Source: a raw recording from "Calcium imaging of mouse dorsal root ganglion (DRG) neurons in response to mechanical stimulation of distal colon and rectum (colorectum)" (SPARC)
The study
The authors image calcium in whole dorsal root ganglia (DRG), ex vivo and still connected to the mouse distal colon and rectum, to characterize how colorectal sensory neurons respond to mechanical and chemical stimuli and which ganglia they lie in.

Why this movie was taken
It is one of many recordings across ganglia, mice and stimuli, not chosen for what it shows. It films the L2 DRG of a male mouse (20.7 weeks, zymosan group). VGLUT2 sensory neurons express GCaMP6f (brighter when calcium rises). The stimulus, read from the file name, is fluid flow along the colorectal lining (mucosal shear); onset times are not recorded. Only a small share of a ganglion's neurons serve the colon. Widefield; 175 frames over about 35 s (timing inferred from this mouse's other recordings), one in 12 of 2100 kept, so brief events can be missed. Scale unknown. Top: fluorescence as deposited, reduced in size. Bottom: same field, aligned, each spot's rise over baseline relative to its surroundings (black none, white 5%), lightly smoothed. It hides field-wide changes; focus shifts, movement or debris can light it up, and rings or crescents appearing when tissue shifts are probably dust on the optics.

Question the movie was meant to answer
Do any cells in this ganglion change their calcium signal during the recording, and if so where and when?

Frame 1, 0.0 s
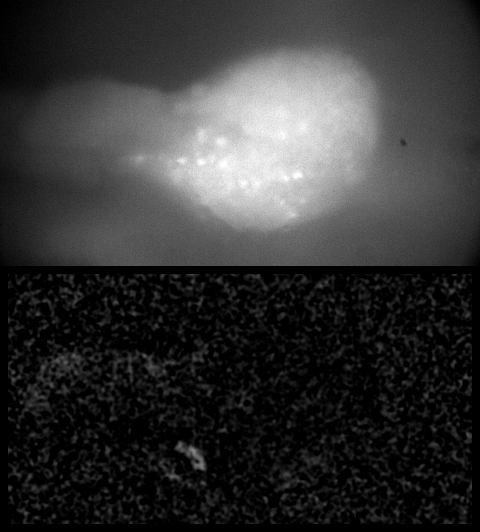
The dorsal root ganglion holds the cell bodies of sensory neurons, each with a single axon that splits: one branch runs to the periphery, here for a minority to the colon and rectum, and the other enters the spinal cord. When flow shears the mucosa, force-sensitive endings can depolarise. If spikes reach the soma, voltage-gated calcium channels open, and in VGLUT2 neurons GCaMP6f brightens within a fraction of a second, then fades over about a second or more as calcium is cleared. The experiment asks which L2 somata, if any, do this; the zymosan group presumably tests whether colonic irritation alters sensitivity.

The ganglion now looks at rest. It forms a bulb tapering into a dimmer nerve or root, and a dozen or more bright, soma-sized spots lie mostly in the half nearer that taper and along one margin. Their steady brightness may reflect high GCaMP expression, raised resting calcium or simply a superficial position, so it does not show firing. The diffuse glow between them probably comes from deeper, out-of-focus neurons. The change map shows no compact, soma-shaped rise. Its one clear feature, an arc near the taper, is wider than a single soma and crescent-shaped, so it is more likely dust revealed by a tissue shift than a calcium response.

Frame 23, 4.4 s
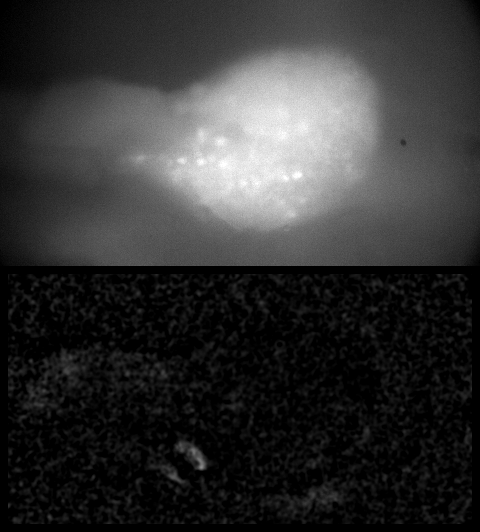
No L2 neuron shows a convincing calcium response over these 4.4 s. The bright somata near the taper and along the margin keep roughly the same brightness, and none produces the compact rise and decay expected from a spike burst. Colon-serving neurons here may be silent, because shear has not begun or does not recruit them, or they may lie too deep to resolve. Isolated spikes could also fall between the kept frames.

The arc persists without decaying, and a second, parallel strip now faces it across the ganglion's edge, partly outside the tissue. A firing soma would not straddle that boundary, which strengthens the dust reading. The faint, broad glow along the opposite part of the same margin shifts and changes shape, while small spots there look slightly less sharp, so a small tilt or focus drift is likelier than neurons activating together. The weak haze over the adjoining nerve or root is similarly diffuse and does not establish axonal calcium entry.

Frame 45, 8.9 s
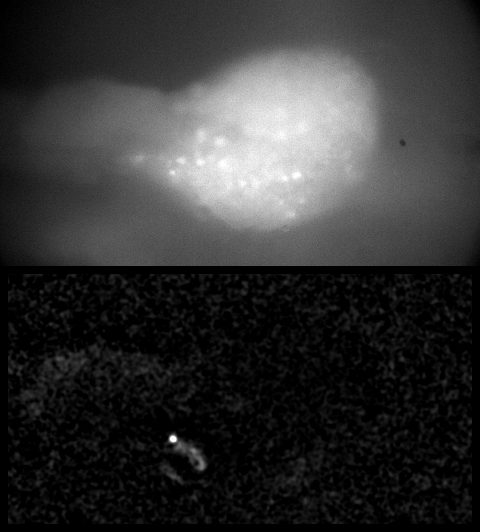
One L2 neuron beside the taper, at the ganglion's margin, now raises its somatic calcium, giving the first convincing response. Its compact, soma-sized GCaMP6f rise begins at about 6.2 s, reaches some 7% within 0.5 s, holds near that level until 7.8 s, then climbs again to a peak of about 15% at 8.6 s, beyond the map's 5% ceiling. The same cell, barely visible before, now stands out in the raw fluorescence, while its neighbours stay steady.

A single spike's signal would probably be fading within this time. The two-step climb over about 2.4 s therefore suggests repeated spiking that intensifies, with calcium entering through voltage-gated channels faster than pumps clear it; release from internal stores could contribute. Shear-sensitive colonic endings could drive this, but spontaneous firing is also possible without a stimulus onset time.

The ganglion also moves briefly: at 4.8 s a dark patch with a bright rim opens along the far margin and the tissue shifts slightly sideways, settling by about 5.4 s. The rise starts almost a second after that and stays confined to one soma, so movement does not create it. The arc and its facing strip do not brighten with the cell, so they still look like artefact.

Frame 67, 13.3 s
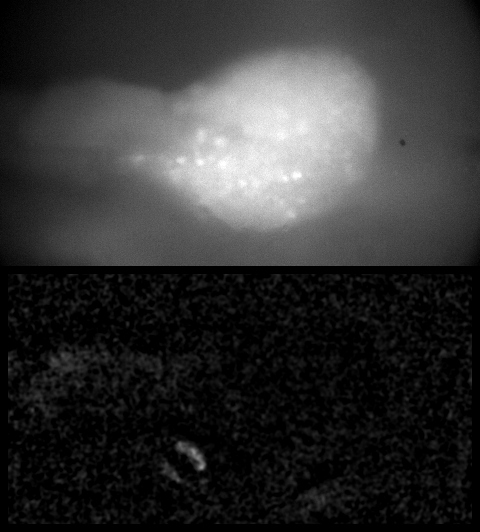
The first L2 neuron is now clearing its calcium while a second one fires briefly. The cell beside the taper dims steadily from 8.9 s and is nearly gone by 11.9 s, with its soma again barely distinct in the raw fluorescence. This smooth fall over about 3 s suggests that spiking stopped or slowed sharply, letting membrane pumps, exchangers and internal stores remove calcium, with GCaMP6f's own unbinding adding some lag.

The second soma, farther inside the ganglion, brightens between 10.3 and 11.1 s, then fades by 11.9 s and is lost by 13.3 s. Its weaker, shorter signal probably reflects fewer spikes, though its depth or a peak between kept frames could make it look small.

The neurons start more than 3 s apart, so tissue movement is an unlikely common cause. They may have different colonic receptive fields or thresholds, or be firing spontaneously. The arc outlasts both responses, supporting the artefact reading.

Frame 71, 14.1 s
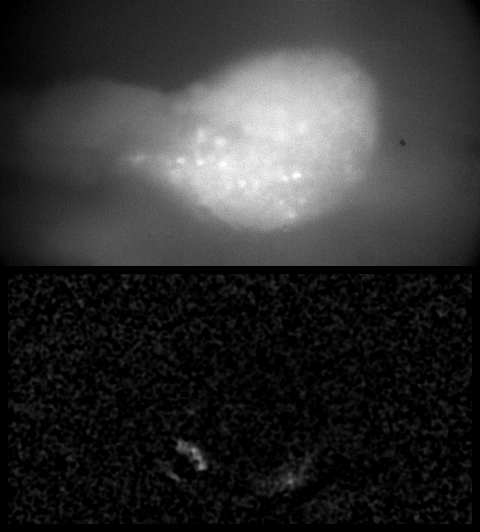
No L2 neuron produces a clear new calcium response over this 0.8 s. Fluorescence instead falls across the whole field after 13.7 s: by 14.1 s the ganglion has lost about 2 to 3%, the adjoining nerve or root about 6%, and even the tissue-free surroundings about 5%. A loss shared with the empty bath cannot be calcium clearing, so the haze that disappears over the nerve says nothing about its axons. A change in illumination, in the fluid above the preparation or in focal height could all cause it.

Over the same interval a broad glow builds inside the ganglion's margin on the far side from the taper. Its brightest point lies on a margin soma that was already bright at rest. That neuron could be starting to fire, with calcium entering its soma, but a bright cell also gives a false rise when it shifts or defocuses. A compact signal that outlasts the surrounding glow would favour firing.

The two neurons that responded earlier remain quiet, and the arc persists.

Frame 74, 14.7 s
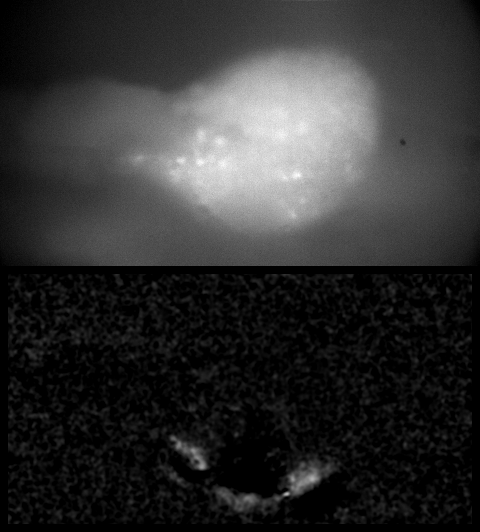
The ganglion is moving or tilting, and no L2 neuron shows a convincing new calcium response. The margin is nearly unchanged until 14.3 s. By 14.5 s a broad dark patch opens inside it with a brighter rim along its edge, and both strengthen by 14.7 s. In the raw fluorescence, the ganglion's edge there spreads outward and blurs, and several small somata fade into the glow while those near the taper stay distinct. Calcium clearance would dim individual cells without blurring the tissue edge, so local defocus is the better explanation.

The margin soma suspected of firing does not keep its compact peak. The glow now lies beside it, and the tiny bright point sits at the ganglion's edge, so firing there looks less likely. The arc changes shape too, as an artefact of tissue shift would.

Flow in the colon could be tugging the attached nerve, but this does not date shear onset. Weak responses under the moving region could now be masked.

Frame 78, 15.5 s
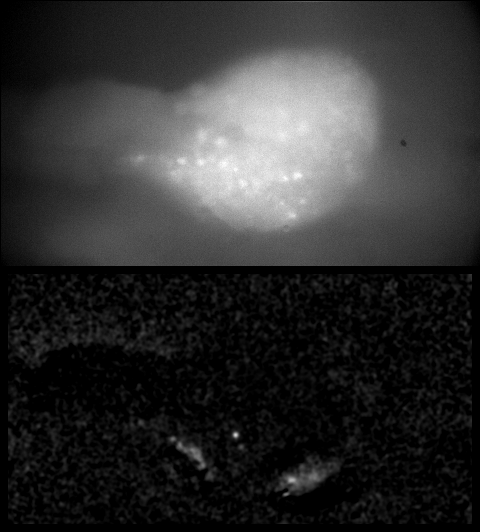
The second L2 neuron is probably firing again, about 4.5 s after its first response began. A compact GCaMP6f signal appears by 14.9 s at the same soma, just inside the bright cluster near the taper, strengthens through 15.3 s and is still bright at 15.5 s, matching a small spot in the raw fluorescence. A rise sustained for about 0.6 s suggests that spikes are still adding calcium faster than it is cleared. Recurrence in one cell fits either repeated stimulation or spontaneous bursting.

The ganglion is also returning toward focus, unevenly: small somata reappear, the edge sharpens, and the dark patch and its rim largely vanish by 15.5 s. Refocusing could exaggerate this cell's signal, yet it lights up while the patch is still dark, and most somata regaining sharpness show no comparable rise. Its fainter neighbour at 15.5 s is too weak to call.

The margin soma regains a compact peak as it sharpens, so firing there is still unresolved. The nerve or root keeps dimming together with the tissue-free surroundings, so its darkening is not axons clearing calcium.

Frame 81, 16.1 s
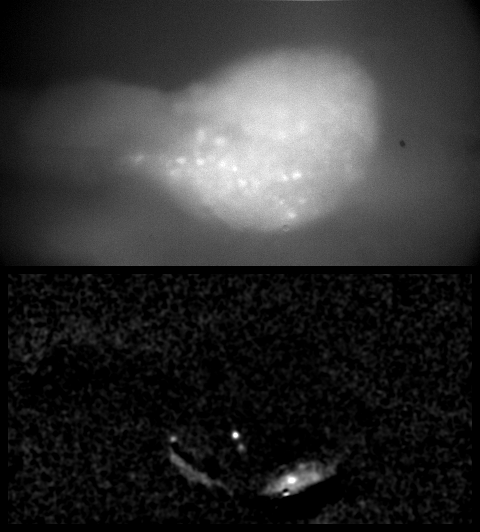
The second L2 neuron is still loading calcium, and a weaker cell beside it now seems to be joining in. The second neuron's compact GCaMP6f signal strengthens steadily through 16.1 s, more than a second after it reappeared, which favours repeated spiking over a single spike. Its neighbour, too faint to call at 15.5 s, also builds gradually. It is probably a third neuron firing less or lying deeper, and shared drive is possible but unproven.

A small spot at the arc's end strengthens too, and stays put when the arc thins and shifts away from it by 16.1 s. It lies about where the first responder fired, so that neuron may be firing again.

The margin soma is different: its peak vanishes at 15.7 s as the cell blurs, then returns strongly as it sharpens. Calcium would hardly clear and recover so fast, so motion explains most of this, though firing could be hidden beneath. The second neuron's smooth rise through that wobble strengthens its case as real activity.

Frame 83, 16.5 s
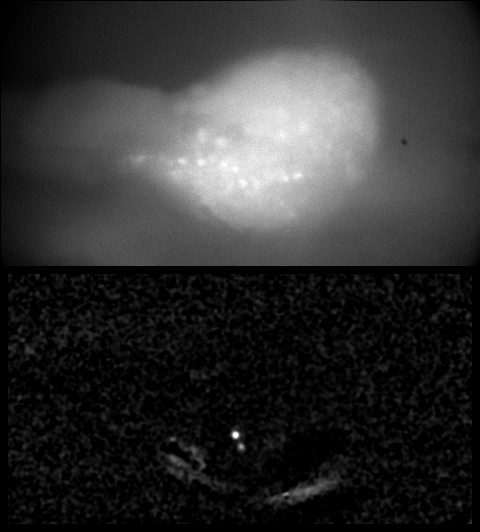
The second L2 neuron and its neighbour both keep their calcium high while the tissue moves out of focus again. The second neuron's compact GCaMP6f signal holds at the map's ceiling, so any further climb is hidden, and the neighbour brightens slightly. About 1.6 s after the second neuron's renewed signal appeared, neither is fading, which suggests continuing spikes are offsetting calcium clearance. The neighbour's gradual build-up through the wobble makes its own firing more convincing, whether or not the two share an input.

The margin soma weakens by 16.3 s and loses its peak by 16.5 s, as it and nearby somata blur and the dark patch returns. This third loss of its peak with defocus favours motion over firing. Such repeated movement could come from fluid flow or colonic contraction pulling the nerve, though neither is visible.

The spot where the first responder fired also fades, while the arc beside it splits into loops. Renewed firing there is therefore less secure than I suggested.

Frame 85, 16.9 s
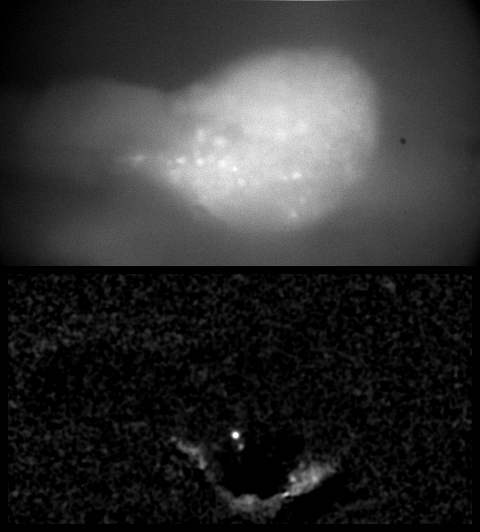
The second L2 neuron is still holding its calcium high, about 2 s after its signal reappeared, while a larger movement sweeps the tissue beside it. Its compact GCaMP6f signal stays at the map's ceiling through 16.9 s, so firing has probably continued, although a slow decline above that ceiling would be hidden. Its neighbour holds at 16.7 s and weakens by 16.9 s. That could be calcium clearing as spiking slows, but the cell now lies at the edge of the spreading dark patch, so defocus may be dimming it instead.

Small margin somata briefly sharpen at 16.7 s, then many blur again by 16.9 s as the patch widens and its rim extends along the ganglion's edge. Two small peaks emerge within the far margin's glow, but they rise with it, so they do not establish new firing. The first responder shows no separate calcium rise, only a faint spot at the tip of the changing arc.

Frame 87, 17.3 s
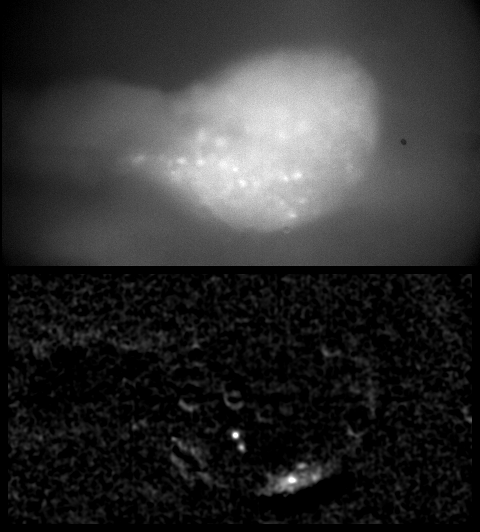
The second L2 neuron still holds its calcium high, about 2.4 s after the signal reappeared, and its neighbour probably never stopped firing. The neighbour's GCaMP6f signal recovers through 17.1 and 17.3 s as the dark patch beside it shrinks away and the margin sharpens. Its dip at 16.9 s was therefore more likely defocus than the calcium clearance I offered as one reading. Both somata stay bright through opposite phases of the wobble, which fits ongoing spikes balancing calcium removal, although the map's ceiling hides the second neuron's exact course.

The margin soma regains its compact peak for another time as nearby small somata come back into focus, and two fainter peaks rise within the same glow. That repeated link to sharpness still favours motion, without excluding firing. The ganglion has also shifted sideways: faint rings and crescents appear together across it, as expected from dust rather than neurons. The first responder shows no separate rise.

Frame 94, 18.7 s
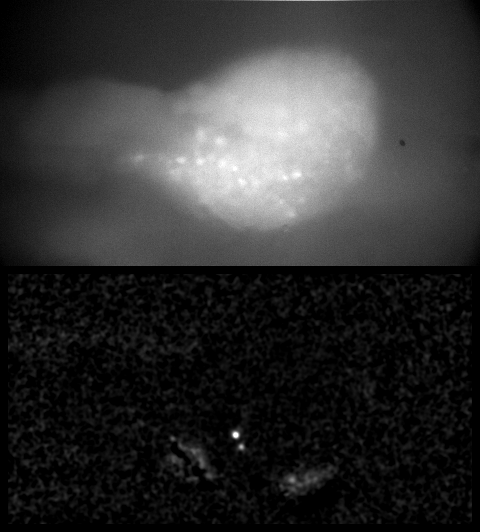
The second L2 neuron is still holding its calcium high, now about 3.8 s after the signal reappeared and far longer than its own first, brief response. Its GCaMP6f signal stays compact and at the map's ceiling while the tissue shifts, so sustained or repeated spiking is the likeliest source, although slow clearance above that ceiling would be hidden. Its neighbour remains active but looks slightly weaker from about 18.1 s, perhaps because its firing is slowing. The two cells may therefore not be tightly coupled, but the difference is small.

The margin soma keeps its peak through 18.5 s, then loses most of it by 18.7 s together with the whole surrounding glow. Many neurons would hardly clear calcium in unison within 0.2 s, so this again points to motion. The ganglion also shifts back sideways: the dust rings fade between 17.7 and 18.3 s, while the arc changes shape. The first responder shows no secure new rise.

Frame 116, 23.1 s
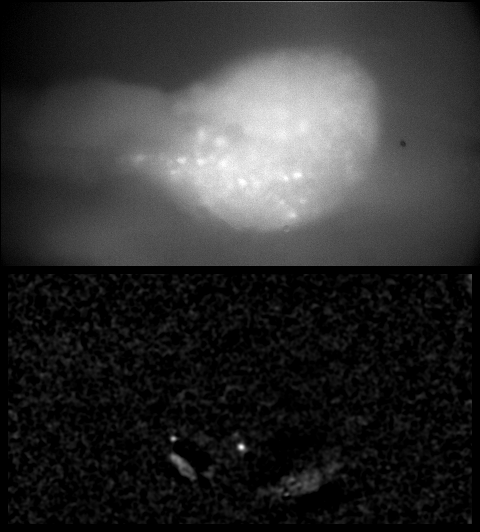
The three active L2 neurons now go separate ways. The second neuron finally clears its calcium: its GCaMP6f signal slips from about 19.3 s, falls faster from 20 s, is halved by 20.9 s and nearly gone by 23.1 s. Spiking has probably stopped or slowed sharply, leaving pumps and exchangers to remove the calcium. Its neighbour does the opposite, strengthening by 19.5 s and staying bright through 23.1 s. The neighbour's signal centres just beside a soma already bright at rest, which does not brighten with it, so a separate neuron pressed against that soma is firing. These opposite courses show the two active cells do not simply share one drive.

The first responder fires again while the second clears, jumping from about 3% at 20.1 s to 14% at 20.9 s, as high as its first response. It halves by about 22.1 s, shows a slight second rise near 22.5 s, possibly a few more spikes, and is still clearing at 23.1 s. The 0.8 s rise suggests a shorter burst than its first. Recurrence fits repeated stimulation or spontaneous bursting.

The margin soma's peak vanishes near 19 s and 21.7 s, returns each time, and is lost by 23.1 s with its surrounding glow, still favouring motion.

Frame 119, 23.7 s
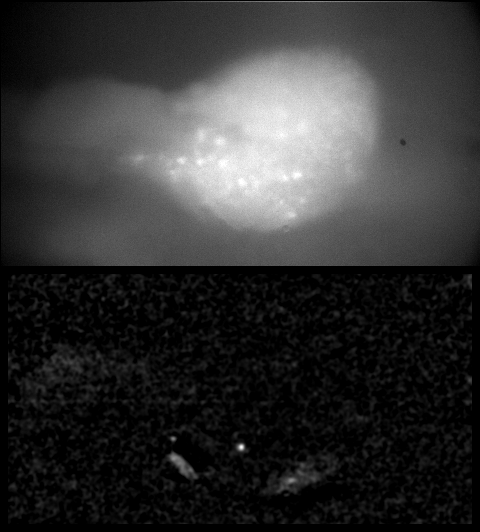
The second L2 neuron's neighbour is now the only cell clearly keeping its calcium high, about 8 s after it was first suspected of firing. Its compact GCaMP6f signal barely changes from 23.1 to 23.7 s, so calcium entry and removal are probably near balance, most simply through continued spiking. A lasting calcium load that the cell clears slowly could look similar. The second neuron's last faint trace disappears, and the first responder's small spot dims further, to about a third of its peak, as expected if both have stopped bursting and are finishing clearance.

The margin soma regains its peak within 0.2 s, together with the glow around it, and both weaken by 23.7 s. The neighbour's steadiness through this swing shows that the movement is not producing its signal. Fluorescence also rises across the whole field, by about 6% over both the nerve or root and the tissue-free surroundings, so the haze that builds over the nerve is not axonal calcium entry. No new neuron joins in.

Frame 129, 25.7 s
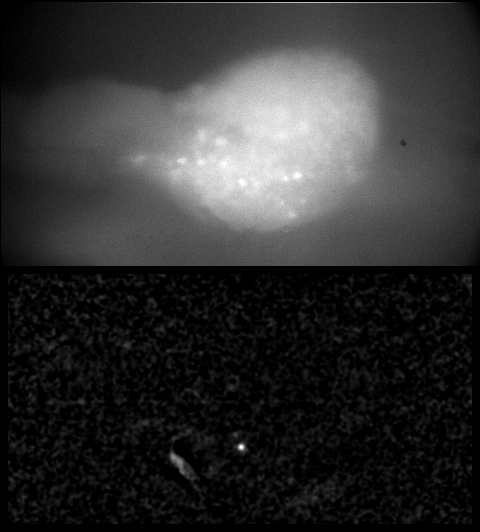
The second L2 neuron's neighbour still holds its calcium high, about 10 s after its signal was first suspected, and no other cell fires convincingly. Its compact GCaMP6f signal shows no clear decay over these 2 s, and its soma stays distinct in the raw fluorescence. With pumps and exchangers removing calcium all the while, ongoing spiking remains the simplest source, perhaps from a slowly adapting ending under continued force. Intrinsic tonic firing or unusually slow clearance could give the same plateau. The first responder's spot fades into the background by about 25.1 s, ending its second event.

The margin's dark patch and rim reappear at 24.1 s but nearly vanish by 24.7 s. The nerve haze persists until 25.3 s, then disappears as the nerve and the tissue-free surroundings dim together by 6 to 7%, so it again reports field-wide light rather than axons clearing calcium. By 25.7 s the margin soma is sharp yet shows no peak. Sharpness alone therefore does not create its signal; the tissue has probably returned close to its baseline position, which still fits motion. The neighbour's plateau outlasts these shifts.

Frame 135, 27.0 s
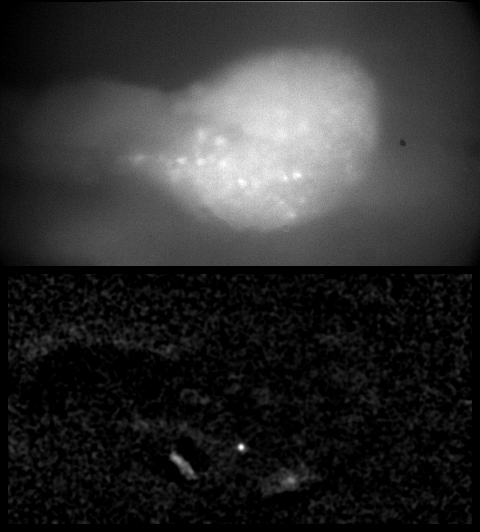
The second L2 neuron's neighbour remains the only convincingly active cell, its calcium still high about 11 s after its signal was first suspected. Its compact GCaMP6f signal shows no decay over these 1.3 s, so calcium entry and clearance still look balanced. This extends the plateau without deciding between continued spiking and slow clearance. The first responder and the second neuron show no renewed rise, so the neighbour's activity is not drawing in the other cells.

The margin soma's weak peak appears within its glow by 26.1 s, sinks by 26.6 s and returns by 27.0 s. A soma firing in brief bursts could fluctuate this way, but the surrounding glow rises and falls with it, so tissue movement remains likelier. The body of the nerve or root darkens by about 5%, leaving only a faint rim along its edge, while the tissue-free surroundings dim by about 4%. The fall is therefore mostly a field-wide loss of light and gives no sign of calcium changing in particular axons.

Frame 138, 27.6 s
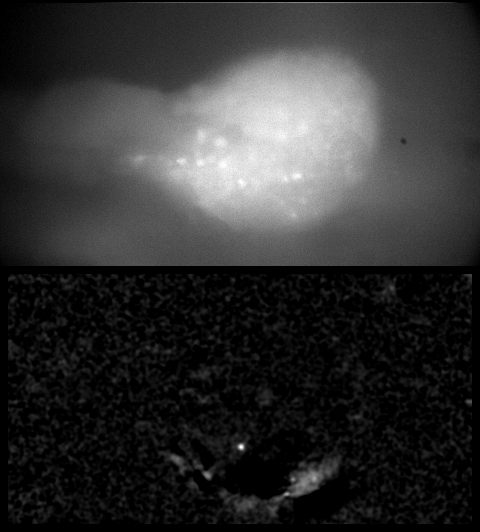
The second L2 neuron's neighbour keeps its calcium high while the ganglion moves out of focus around it. Its compact GCaMP6f signal is steady from 27.0 to 27.6 s, even as the dark patch opens right up to it. This local motion is therefore not creating the plateau, though continued spiking and slow clearance still cannot be told apart.

The margin soma's peak strengthens at 27.2 s, then weakens by 27.6 s as the glow spreads past it and the small somata nearby blur with the ganglion's edge. This time the whole field brightens as the patch opens, by about 9% over the nerve or root and 6% in the tissue-free surroundings, whereas it dimmed when the patch opened at 14.5 s. The field-wide light and the margin's defocus can thus change in either combination. The defocus itself resembles the earlier episodes and could reflect a recurring pull or tilt, perhaps from flow or colonic contraction, rather than a group of neurons firing.

A faint spot appears near the first responder, but as part of the splitting arc, so renewed firing there is not established.

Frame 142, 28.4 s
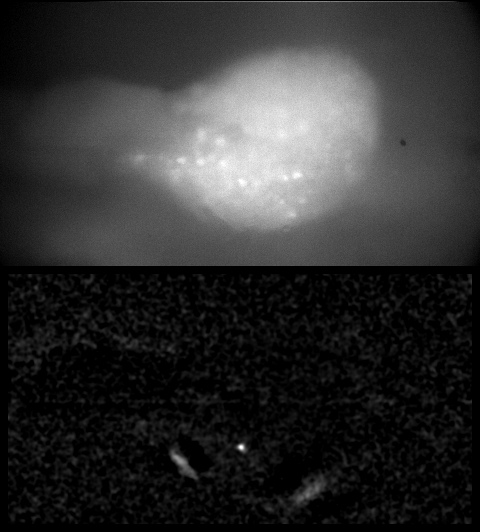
The second L2 neuron's neighbour keeps its calcium high through another swing of the tissue, nearly 13 s after its signal was first suspected. Its compact GCaMP6f signal barely changes while the dark patch beside it shrinks away by 28.4 s, so it holds as the movement reverses as well as when it began. Calcium entry and removal still appear balanced, with continued spiking or slow clearance both possible. A faint shoulder appears on one side at 28.4 s, too weak to call another cell firing.

The first responder is probably silent: the spot near it fades from 27.8 s and is gone by 28.4 s as the split arc re-forms into one strip, so it most likely belonged to the artefact. The margin soma and a fainter spot lose their peaks by 28.0 s, before the broad glow fades, while small somata there reappear. Weak haze over the nerve comes and goes with the whole field, which peaks at 28.0 s and then dims by about 9% over the nerve and 7% in the tissue-free surroundings, so it is not a sign of axonal calcium.

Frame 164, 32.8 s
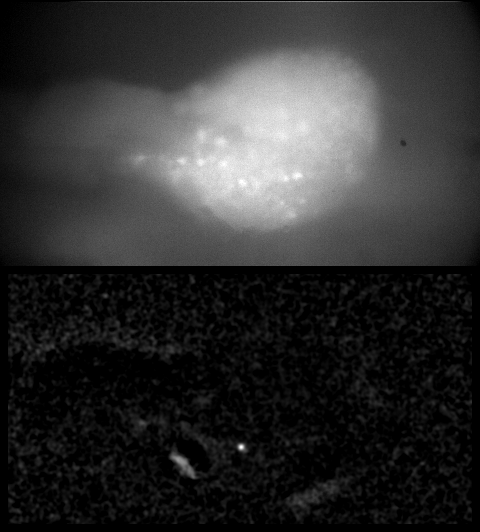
The second L2 neuron's neighbour still holds its calcium high, about 17 s after its signal was first suspected, and no other cell joins it. Its GCaMP6f signal stays compact with no visible decay over these 4.4 s, although a slow decline could be hidden near the map's ceiling. The first and second neurons each lost half their signal within about 1 to 2 s once they began to clear, so slow clearance now looks less likely here, unless this cell handles calcium very differently. Continued, fairly regular spiking fits better, whether from a slowly adapting colonic ending or intrinsic tonic firing. The faint shoulder seen at 28.4 s is gone by 29.2 s, so it was not a lasting response.

The margin glow and its dark patch now pulse weakly, peaking near 29.2, 30.6 and 31.9 s and fading between, without a distinct soma peak. The even spacing of about 1.3 s suggests a rhythmic mechanical pull on the tissue rather than neurons firing. Two very faint spots nearer the taper barely exceed the flicker, so they do not establish firing.

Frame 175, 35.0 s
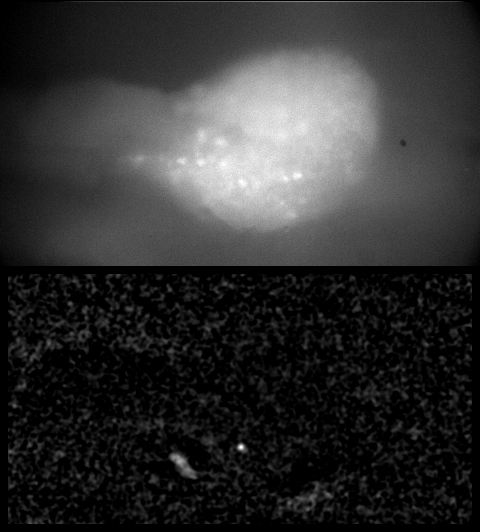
The second L2 neuron's neighbour still holds its calcium high as the recording ends, about 19 s after its signal was first suspected, and no other cell responds. Its compact GCaMP6f signal shows no visible decay, so continued spiking remains the likeliest source, though its offset is never seen.

The margin glow and dark patch peak near 33.2 s, nearly vanish by 33.8 s, return by 34.5 s and weaken by 35.0 s, while the neighbour stays steady. This continues the rhythm of about 1.3 s, which hints at pulsing flow or perfusion rather than large propagating colonic contractions, which in isolated mouse colon recur about every 2 min (PMC8511480). A faster pulsation sampled by the kept frames could look the same. The faint spots near the taper do not develop into responses.

Overall, three L2 somata respond convincingly: the first twice, the second once briefly and again for about 8 s, and its neighbour to the end. Their different timing argues against movement or one shared drive, but without shear onset or proof of colonic projection, none can be called shear-evoked.

